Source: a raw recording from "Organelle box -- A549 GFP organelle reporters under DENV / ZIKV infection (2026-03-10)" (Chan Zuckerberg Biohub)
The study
Live A549 human lung adenocarcinoma cells, each well carrying one GFP-tagged organelle marker, were imaged in 3D every 6 h on a spinning-disk confocal in two uninfected wells, one Dengue-virus well and one Zika-virus well. The collection allows organelles and cell shape to be compared across these conditions.

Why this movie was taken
It is one of 32 uninfected control fields with this marker (wells A1 and B1); this one is from well A1. It was not chosen for what it shows and may be uneventful. Left: GFP-tagged NPM1, a nucleolus marker, as a maximum projection that may not span the cells' whole depth; gamma 0.7, fixed contrast, brightest parts can saturate. Right: label-free phase of the same field, one plane, reconstructed from brightfield. No virus was added and no channel reports infection. There are only 4 frames, at 0, 6, 12 and 18 h after the first frame; 0.353 µm per pixel. Cells can move, divide or detach unseen between frames. Bleaching, drift and focus are not corrected. Fields of one well may overlap and are not independent replicates.

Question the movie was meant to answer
Without virus, what do the NPM1-GFP signal, cell number and cell shape look like over 18 h, as a baseline for the infected wells?

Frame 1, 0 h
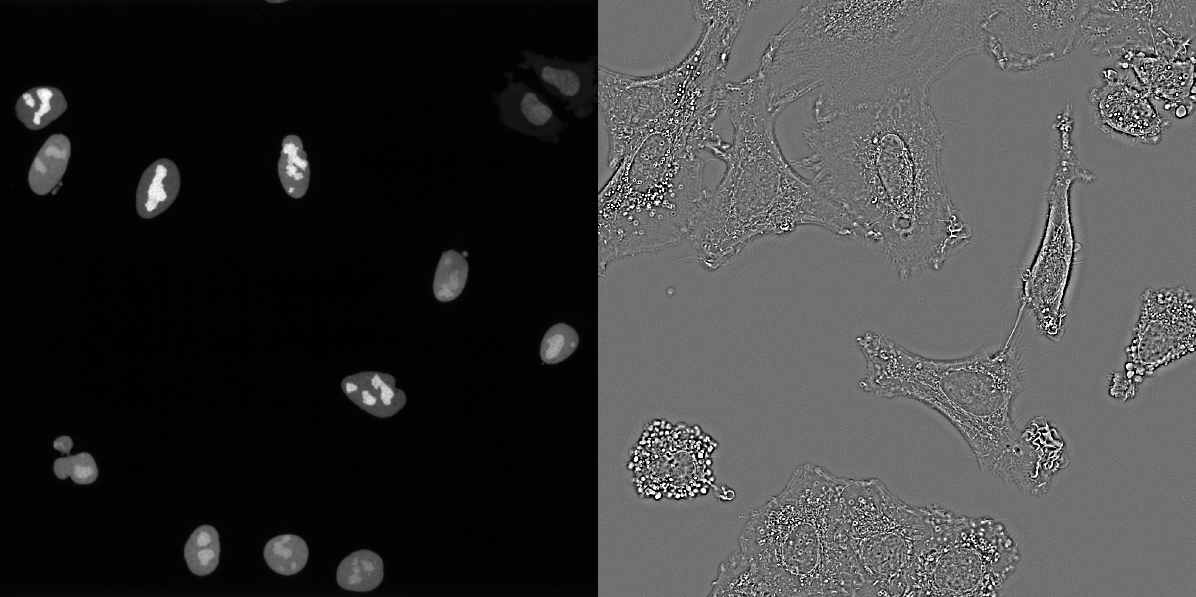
These A549 lung carcinoma cells carry GFP-tagged NPM1, an abundant protein of the nucleolus's outer granular component, where ribosomal subunits are assembled. From other work, NPM1 oligomers condense with rRNA and ribosomal proteins (PMC5827731) and shuttle between nucleolus, nucleoplasm and cytoplasm (PMC11312075). NPM1 moves into the nucleoplasm in nucleolar stress (PMC5133708) and disperses when the nucleolus disassembles in mitosis, so its distribution reports nucleolar organisation. This virus-free well sets a baseline for NPM1 pattern, cell number and shape against which the Dengue and Zika wells can be judged.

The sparse population already holds two distinct NPM1 patterns. About 13 nuclei are in view, none visibly in mitosis. Four concentrate NPM1 in large, irregular, often fused nucleoli, about 3 to 5 times as intense as their nucleoplasm; the others have weaker nucleoli, less than twice as intense as a usually brighter nucleoplasm. This could reflect differences in expression, cell cycle or nucleolar stress, which one frame cannot separate.

Two neighbouring cells also hold NPM1 in the cytoplasm. They are compact and blebbed, with small nuclei (about 80 µm², against roughly 145–250 µm² in most others) and barely formed nucleoli, so they are probably recent daughters still re-importing NPM1, although stress remains possible. Most other cells are flat and spread and one is spindle-shaped, but two more are compact with vesicles or blebs at their surface. One of these has a lobed nucleus with a separate nuclear fragment, suggesting damage or faulty division, and small bodies beside other nuclei may be micronuclei. Nuclear defects therefore appear possible without virus.

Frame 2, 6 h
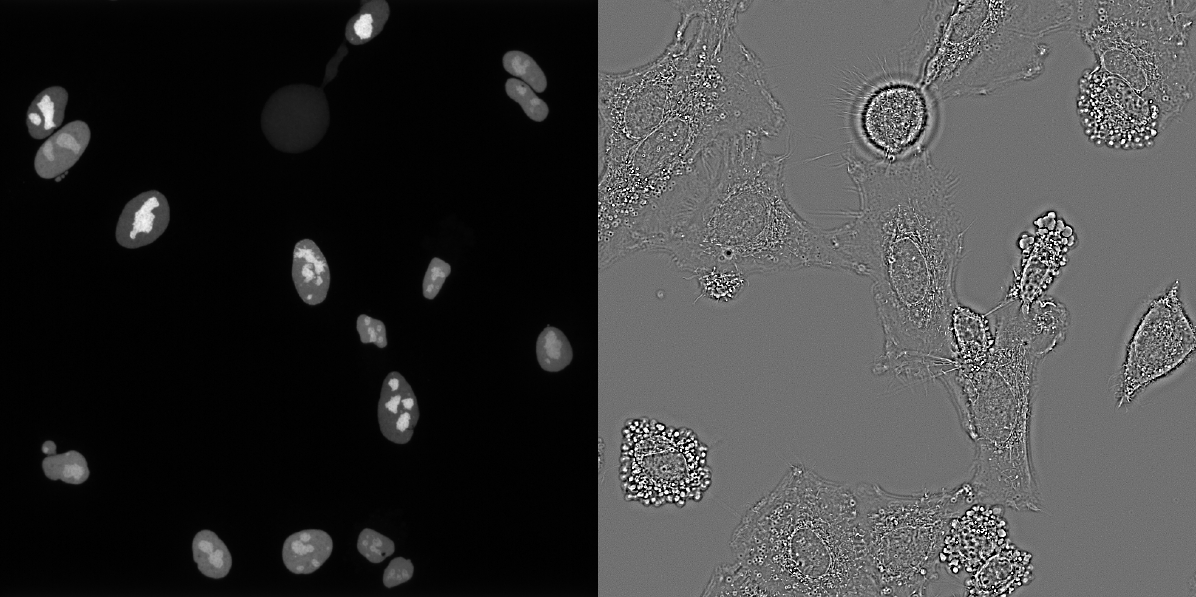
Proliferation continues without virus, and one cell has been caught in mitosis. This cell has rounded up to about 24 µm across, held by retraction fibres, with diffuse NPM1 and no nucleoli, as expected once mitotic kinases halt rRNA synthesis, CDK1 blocks NPM1's RNA binding (PMC13631568) and the nuclear envelope opens. It is probably the very large flat cell whose nucleus lay at the top edge at 0 h, because its fibres cross bare substrate that the flat cell covered then. A faint tail beside it probably holds its cytoplasm.

Two divisions probably finished between frames: the spindle-shaped cell's single nucleus and one lower-edge nucleus are each replaced by two about half the size. These already contain several small nucleoli, with only faint cytoplasmic NPM1, suggesting re-import and nucleolar reassembly. The earlier pair has now lost its cytoplasmic NPM1 while its nuclei have grown by about half, favouring recent daughters over stressed cells. One of that pair has flattened but its sister remains blebbed. Blebs on new daughters suggest respreading, yet respreading can be slow or incomplete, so that shape alone is poor evidence of stress.

The NPM1-rich nuclei keep large, irregular nucleoli as their cells migrate. The cell with the nuclear fragment persists little changed, so its defect is not quickly lethal. About 16 interphase nuclei are now visible: the two divisions add two, and one nucleus entered from the top edge.

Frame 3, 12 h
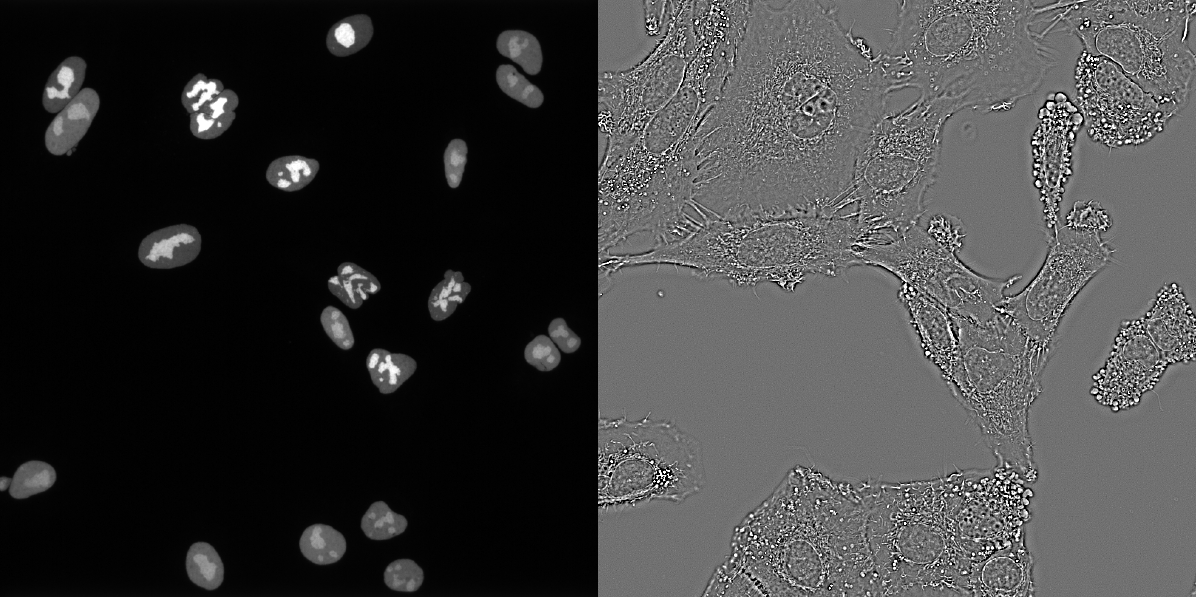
Without virus, proliferation continues, but one mitosis may have failed. The rounded cell is gone, and a very large, flat cell spread where it stood carries a cluster of nuclear lobes packed with intense NPM1. It may have left mitosis without separating, by slippage or failed cytokinesis, and rebuilt nucleoli in one lobed nucleus or in two overlapping ones. Two unseparated daughters lying together remain possible, because neither DNA nor the cell membrane is labelled and the exit was unseen.

The right-edge nucleus is now a close pair, indicating division. In the centre, two large NPM1-rich nuclei are replaced by four smaller ones, probably from two more divisions. The two deeply folded nuclei with branched nucleoli share the dimmer nucleoplasm of one earlier nucleus, and the other two share the brighter nucleoplasm of the second, which suggests the sister pairs, although the brighter pair could also have come from the rounded cell. Folding might follow nuclear re-formation and nucleolar fusion in early G1. All have NPM1 back in nucleoli, and each inferred daughter keeps its proposed parent's strong or weak nucleolar pattern.

The cell with the nuclear fragment has flattened and lost most surface vesicles, so its earlier compact shape was reversible, weakening the case for damage; the fragment persists. About 20 nuclei are visible, counting the lobed cluster as one.

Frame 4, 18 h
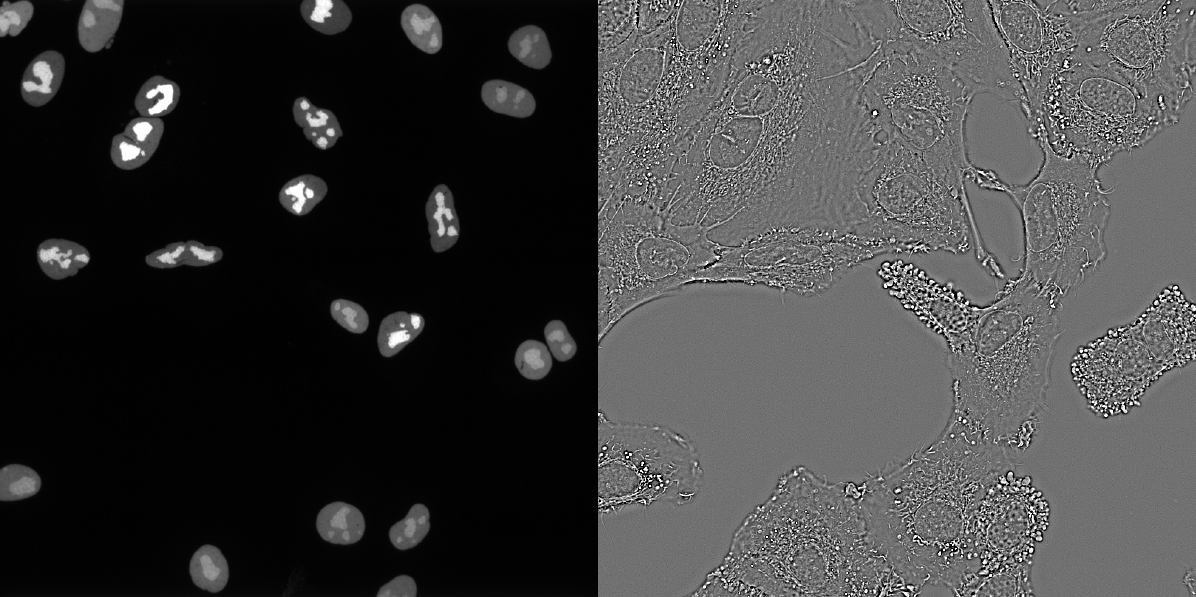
Only one new division is inferred among the uninfected cells in this interval, too few events to show slowing, while the NPM1-rich nuclei remodel. The lobed cluster has opened into a rounded nucleus beside a deeply cleft one, both with intense nucleolar NPM1. Two complete nuclear outlines now lie within one shared ring of perinuclear granules, with no visible cell boundary between them. This favours a binucleate cell after failed cytokinesis over slippage, which would more often leave one nucleus, although its origin remains unseen.

Beside the flat cell, one large NPM1-rich nucleus is replaced by two with similar NPM1 totals, in separate cells, probably a division. One has a deep constriction but a single outline and about the same area as its sister, so it is more likely folded than an overlapping pair. If the central folded nuclei moved upward, as seems likely, one has smoothed while the other stays lobed with more compact nucleoli, consistent with reorganisation after mitosis.

About 23 nuclei are visible; the gain from 20 is that division, one entry and the cluster's separation. None is mitotic, and NPM1 stays nucleolar. Blebbing comes and goes: one of the cells from the early pair has flattened, while a daughter of the former spindle-shaped cell, born before 6 h, is now heavily blebbed. Blebbing is therefore not limited to fresh daughters, and in the infected wells neither blebs nor abnormal nuclei alone would show a viral effect.

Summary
NPM1 condenses with rRNA and ribosomal proteins in the nucleolus's outer layer, so its distribution reports nucleolar organisation. It is known to disperse at mitosis and return as nucleoli reassemble.

At 0 h, about 13 nuclei showed two NPM1 patterns, strongly or weakly nucleolar, and two neighbouring compact cells also held it in the cytoplasm. By 6 h that pair had cleared it and its nuclei had grown, consistent with re-import by recent daughters. One rounded mitotic cell, probably a large flat cell that had lain at the top edge, had diffuse NPM1 and no nucleoli, while two new daughter pairs already had several small ones.

By 12 h the mitotic cell was gone, and a large flat cell in its place held a lobed, NPM1-rich nuclear cluster, possibly from failed division. Folded nuclei with branched nucleoli had appeared in the centre. By 18 h the cluster had opened into a rounded and a cleft nucleus with no visible boundary between them, and the central nuclei probably became smoother or more compact. Every interphase nucleus kept nucleolar NPM1 throughout. The 6 h gaps leave most parentage inferred.

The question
This movie answers it partly. Without virus, NPM1 stays nucleolar in interphase at every time point, but to two degrees: nucleoli are about 3 to 6 times as intense as the nucleoplasm in one group and less than twice as intense in the other. Only the mitotic cell at 6 h lacks nucleoli. Cytoplasmic NPM1 is clear in interphase only in one pair at 0 h, and faint in new daughters at 6 h.

Visible interphase nuclei rise from about 13 to 16, 20 and 23, but migration across the edges and the opening of the cluster contribute, so this is not a division rate or a cell count. Flat, spindle-shaped and compact, vesicle-covered cells all occur; individual cells gain or lose blebs within 6 h, and blebbed cells persist to 18 h without obvious detachment. One field cannot define normal variation. Roughly 60% of nuclei measured here, pooled over time, are of the weak type, against about 7–30% in three other uninfected fields, which also contain lobed nuclei. This field alone would therefore bias the baseline, and it cannot reveal ribosome production or an infection difference.

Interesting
1. The large flat cell with the lobed cluster (12 h) and then two intensely labelled nuclei (18 h) may be binucleate after failed cytokinesis; slippage or two closely apposed daughters are less likely but open. Confidence is moderate for a shared cytoplasm and low for its origin, and DNA content is unknown. Imaging every 5–10 min with DNA and membrane labels would test this.

2. The two NPM1 patterns hardly overlap, and each nucleus followed, and each inferred daughter pair, keeps its type through the movie. That persistence argues against cell-cycle stage or brief stress and suggests subclones differing in the tagged protein's expression or nucleolar binding. Compact, vesicle-covered cells are mostly of the weak type, though some flat cells are too. The pattern is clear, but its cause is uncertain and sister cells are not independent. Lineage tracking, total-NPM1 staining and sorting by GFP level would help.

3. Folded nuclei with branched nucleoli (12 h) seem to give way to smoother nuclei or compact nucleoli (18 h). This may be post-mitotic nucleolar fusion and nuclear-envelope relaxation, or deformation during migration. Confidence is low because identities are inferred; frequent 3D imaging with lamin and cell-cycle reporters could separate these.

